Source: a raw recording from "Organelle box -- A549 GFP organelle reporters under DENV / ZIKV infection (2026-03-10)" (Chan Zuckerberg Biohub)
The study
Live human lung adenocarcinoma cells (A549), each well carrying one GFP-tagged organelle marker, were imaged in 3D every 6 h on a spinning-disk confocal in two uninfected wells, a Dengue-virus well and a Zika-virus well. With the actin marker there are 31 uninfected, 16 Dengue and 15 Zika fields.

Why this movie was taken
It is one uninfected control field, from well B3, in a collection made to follow organelle markers with and without infection. Nobody chose it for what it shows, and it may be uneventful. Left: GFP-tagged ACTB, marking the actin cytoskeleton, as a maximum projection that may not span the cells' whole depth; gamma 0.7, and the brightest parts can saturate. Right: label-free phase of the same field, one plane. There are only 4 frames, at 0, 6, 12 and 18 h after the first; in the infected wells filming began a few hours after virus was added. Scale 0.353 µm per pixel. Cells can move, divide or detach unseen between frames. Bleaching, drift and focus are not corrected. Fields of one well may overlap and are not independent replicates.

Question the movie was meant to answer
Without virus, what do cell shape, cell number and the distribution of the actin marker do over 18 h, as a baseline for the infected wells?

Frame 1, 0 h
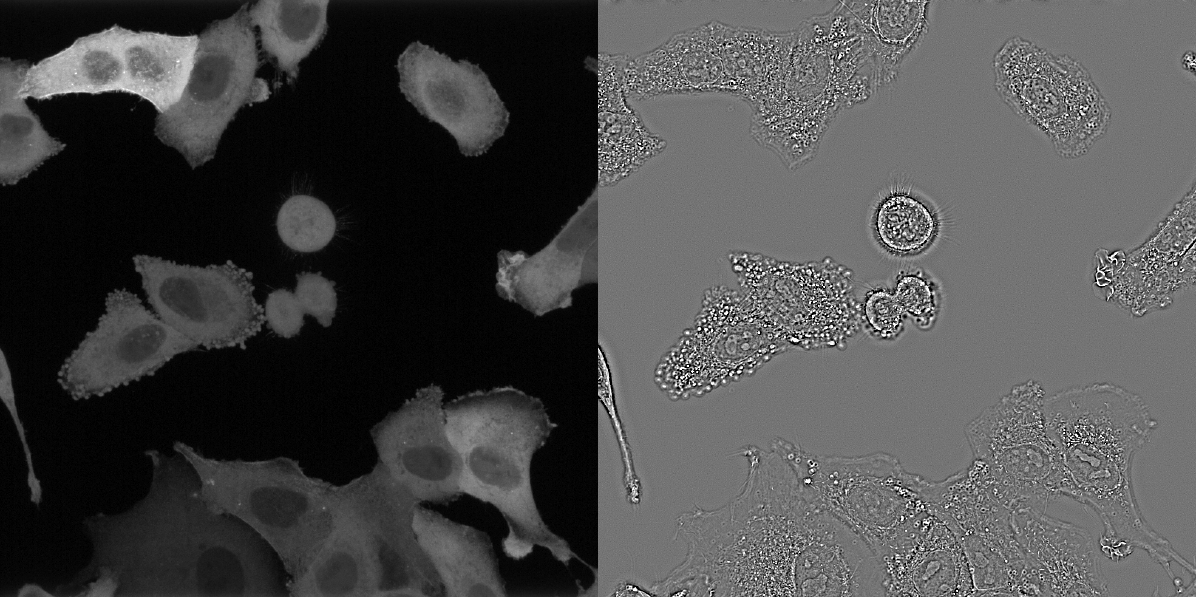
These A549 cells are lung adenocarcinoma epithelium. Their actin is a pool of monomers exchanging with filaments that build the cortex, ruffles and thin protrusions, while myosin pulling on those filaments sets cortical tension. GFP-ACTB reports both forms, so the diffuse cytoplasmic signal probably includes much unpolymerised actin, with darker nuclei where the tag is less abundant. Without virus, this field asks how much cells spread, move, divide and redistribute actin over 18 h, the background against which Dengue or Zika effects must be judged.

The population is subconfluent and already cycling. One cell has rounded up for mitosis, about 22 µm across: its tag fills the cell with no nuclear outline, leaving only faint dark patches, probably chromosomes, and fine retraction fibres still tie it to the substrate. Just beside it, two small joined lobes look like daughters in late cytokinesis, although a blebbing, dying cell is not excluded. Flat neighbours remain in interphase. Two touching cells carry rows of small round blebs along their free margins, suggesting local detachment of membrane from cortex, while another cell bears a folded, actin-rich ruffle. Tag brightness differs severalfold between cells, most likely through expression level. The brightest unit holds two nuclei, so it is either one binucleate cell or two closely joined, equally bright cells, and its concave, actin-lined edge is consistent with tension.

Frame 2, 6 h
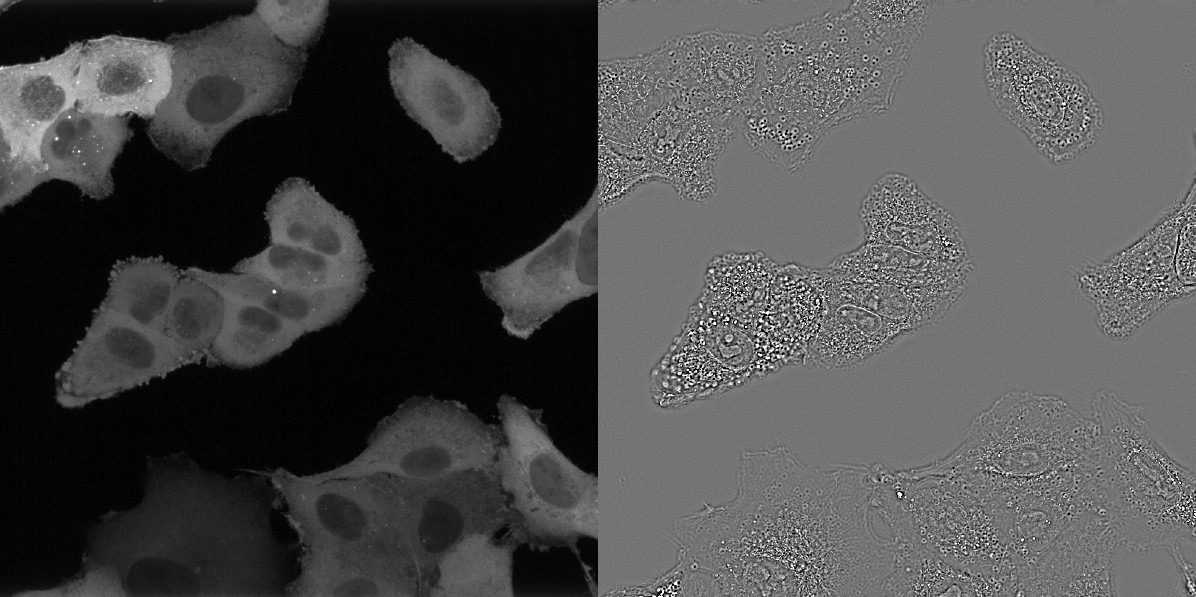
Mitosis has ended and the daughters have rebuilt an adherent interphase shape. Where the rounded cell and the two-lobed pair stood, a flat cluster now holds about four cells with clear nuclear outlines, some lobed. Two of them match the rounded cell's GFP-ACTB level and the other two are dimmer, as the lobes were. Two divisions, each sharing its tag between daughters, would give this, which favours late cytokinesis over death for the pair, although the divisions themselves fell between frames. Respreading probably combined renewed adhesion, relaxing cortical tension and actin-driven protrusion; in other epithelial cells daughters respread along the retraction fibres left from rounding (PMC7614879).

The cluster now adjoins the blebbing pair, where a third nucleus has appeared. Its cell is as dim as the blebbing cells and dimmer than the new daughters, so an unseen division of a blebbing cell is likelier than an arriving daughter. Blebs persist there on still-adherent cells, so they do not signal imminent death.

The brightest "binucleate cell" now shows a boundary with small gaps between its nuclei, so it was probably two abutting cells all along. They have shifted, losing the concave actin-lined edge, and a dimmer neighbour carries bright GFP-ACTB puncta, either actin-rich foci or tag aggregates. The large folded ruffle on the other cell has collapsed, leaving a smaller actin-rich fringe at a different corner, while the isolated cell barely moved.

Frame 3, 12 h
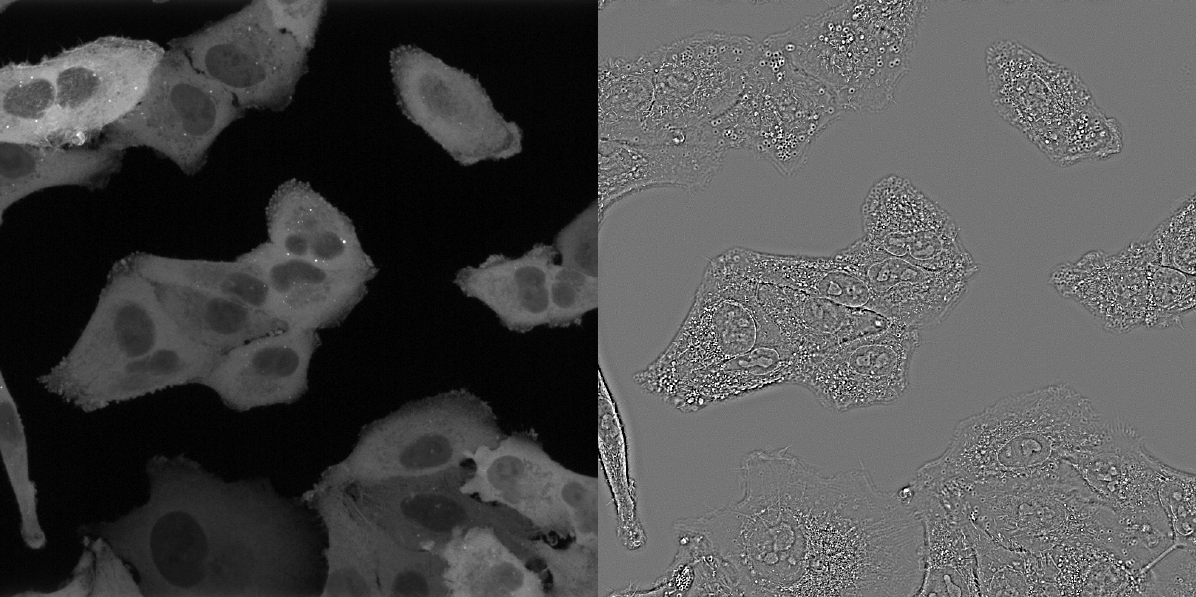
The central cluster has reorganised into a more continuous epithelial island. About seven nuclei sit there at both times, so rearrangement explains the change without needing a division. The formerly blebbing cells have spread and lost most blebs along their free flanks, keeping knobs mainly at the tips. Their cortex has probably re-anchored to the membrane, or pressure has fallen, while the long smooth outer edge suggests tension shared between neighbours. A beaded cleft inside the island shows that contact is still incomplete.

Elsewhere, more cells have probably divided unseen. At the side border, where one bright cell stood, two cells of equal GFP-ACTB level now meet along a shared boundary, each with a lobed or paired nuclear area. Beside the brightest pair, one dim cell with a single large nucleus has become two equally dim, vesicle-rich cells separated by clefts. Daughters inherit similar tag levels, so division fits both sites, although arrival of a neighbour is not excluded.

The gap within the brightest pair has closed, but a fine line still runs between its nuclei in the label-free image, so two tightly joined cells remain likelier than one binucleate cell. The pair has a curled, actin-rich ruffle and fine spikes where it meets its neighbours.

The isolated cell has extended a ruffled end, and a spindle-shaped cell like the one present at 0 h is back at the field's border. Uninfected shape and actin therefore remodel considerably within 6 h.

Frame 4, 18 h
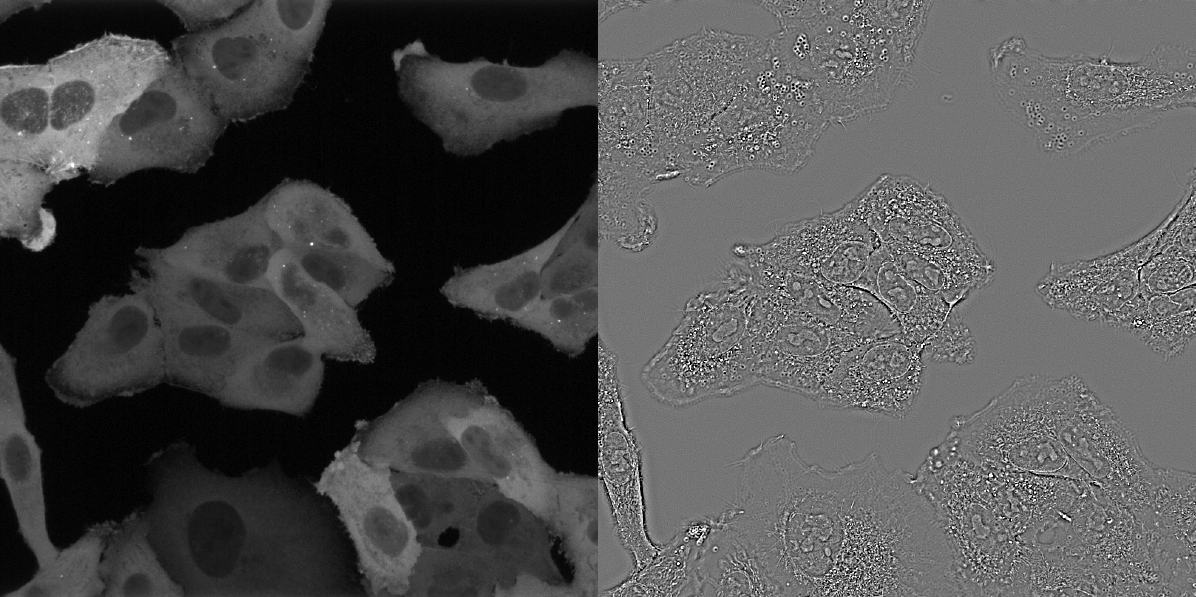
The central cells have closed up into a fuller epithelial sheet: it covers about 17% more area than at 12 h and its outline is less indented, so the cells spread into the gaps rather than contracting together. The leftmost cell has exchanged its knobbed tip for a smoother, broad lamella. Its membrane has probably re-anchored to the cortex, allowing protrusive actin to spread the margin. A seam separates it from its neighbours, whose outer edge still carries torn-looking, spiky protrusions. A brighter cell with GFP-ACTB puncta now wedges between neighbours; it is probably the one that already had an indented nucleus at 12 h, so the indentation need not come from this crowding. About eight nuclei are outlined, one more than at 12 h, from either an unseen division or a nucleus hidden before.

The brightest pair's nuclei are pressed together, but a straight seam now runs between them and the outer edge steps where it ends, favouring two tightly joined cells over one binucleate cell. Below it, a neighbour has formed a curled, GFP-ACTB-rich ruffle. The isolated cell, if it is the same one, has spread by more than half and elongated past the field's border. Its signal has halved while the field's average barely changed, so thinning is likelier than bleaching.

In the lower cluster, cells have rearranged, and a hole of about 40 µm² has a GFP-ACTB level almost as low as cell-free areas, which suits a gap through the sheet better than a vacuole. The uninfected baseline is thus active remodelling, with no clear new mitosis or death.

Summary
A549 cells keep reshaping their actin through monomer–filament exchange, adhesion turnover and, as known from other work, myosin tension. GFP-ACTB reports monomers and filaments together, so its mostly diffuse signal shows margins, ruffles and blebs better than internal filaments.

At 0 h, one cell was in mitosis, held by retraction fibres, and a two-lobed pair beside it was probably finishing cytokinesis. By 6 h, four flat cells occupied that site, with tag levels matching those of the dividing cells, consistent with two completed divisions and respreading. The neighbouring cells blebbed at 0 and 6 h, then lost most blebs by 12 h as the cells joined into an island. By 18 h, this island had filled its gaps and spread about 17% further, with a broad smooth lamella at one end. Between 6 and 12 h, a cell at the side border and a dim cell beside the brightest pair were each replaced by two cells of matched brightness, so both probably divided unseen.

Elsewhere, ruffles came and went and the isolated cell probably spread and elongated by 18 h. The brightest pair, which looked like one binucleate cell at 0 h, showed a boundary at 6 h and a straight seam at 18 h, so it is probably two joined cells. The spindle-shaped cell at 12 h may have been returning, because a similar one lay at the same border at 0 h.

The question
Partly answered. Shape is the clearest: without virus, cells round up, respread, bleb, ruffle and join neighbours within 6 h intervals (all four frames), so none of these alone would indicate infection. Cell-covered area rises steadily, from about 37% to 44, 48 and 56% of the field, and three other uninfected fields rise similarly (from 42–45% to 65–66%). Cell number probably rises too, from roughly 20 visible nuclei to the mid-to-high 20s. Divisions inferred between 0 and 12 h contribute, but border crossing and overlapping or lobed nuclei prevent a growth rate. GFP-ACTB stays mainly diffuse, with changing enrichment at edges and ruffles; a few puncta are present at 0 h and more cells carry them from 6 h. Mean signal within the covered area falls only about 9% over 18 h, so cells that dim much more, such as the isolated one, have probably thinned by spreading; slight bleaching or focus change is not excluded. No death is evident, though losses between frames are possible. One field cannot define the well's variability.

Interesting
1. Small, paired or lobed nuclear areas appear in the newly formed central cells (6–18 h) and in the cells at the side border (12–18 h). They could reflect chromosome missegregation or failed cytokinesis; overlapping cells are an alternative, and in the top central cell at 12 h the label-free outline suggests one notched nucleus rather than two. Lobed and multiple nuclei are also common in other uninfected fields, so they are part of the baseline. Confidence in the cause is low. Test with H2B and membrane markers, imaged every few minutes.

2. The blebbing cells calmed while joining an island (6–12 h). Contact might stabilise the cortex, or blebbing might simply be late respreading after an unseen division. The change is clear; its cause is uncertain. Test with ezrin and myosin reporters, comparing isolated and touching cells, and by blocking E-cadherin.

3. Cells beside the brightest pair contain many ring-like phase vesicles, some already at 0 h and conspicuous from 6 h. The isolated cell has them too by 12 h, and so do cells in another uninfected well, so they are not a sign of infection. They could be lipid droplets, vacuoles or lamellar bodies; A549 cells form lamellar bodies mainly after prolonged culture (PMC5085087), which makes that identity less likely in a short experiment. Their presence is fairly certain, their identity is not, and focus affects how many show. Test with BODIPY, LysoTracker and ABCA3 staining.

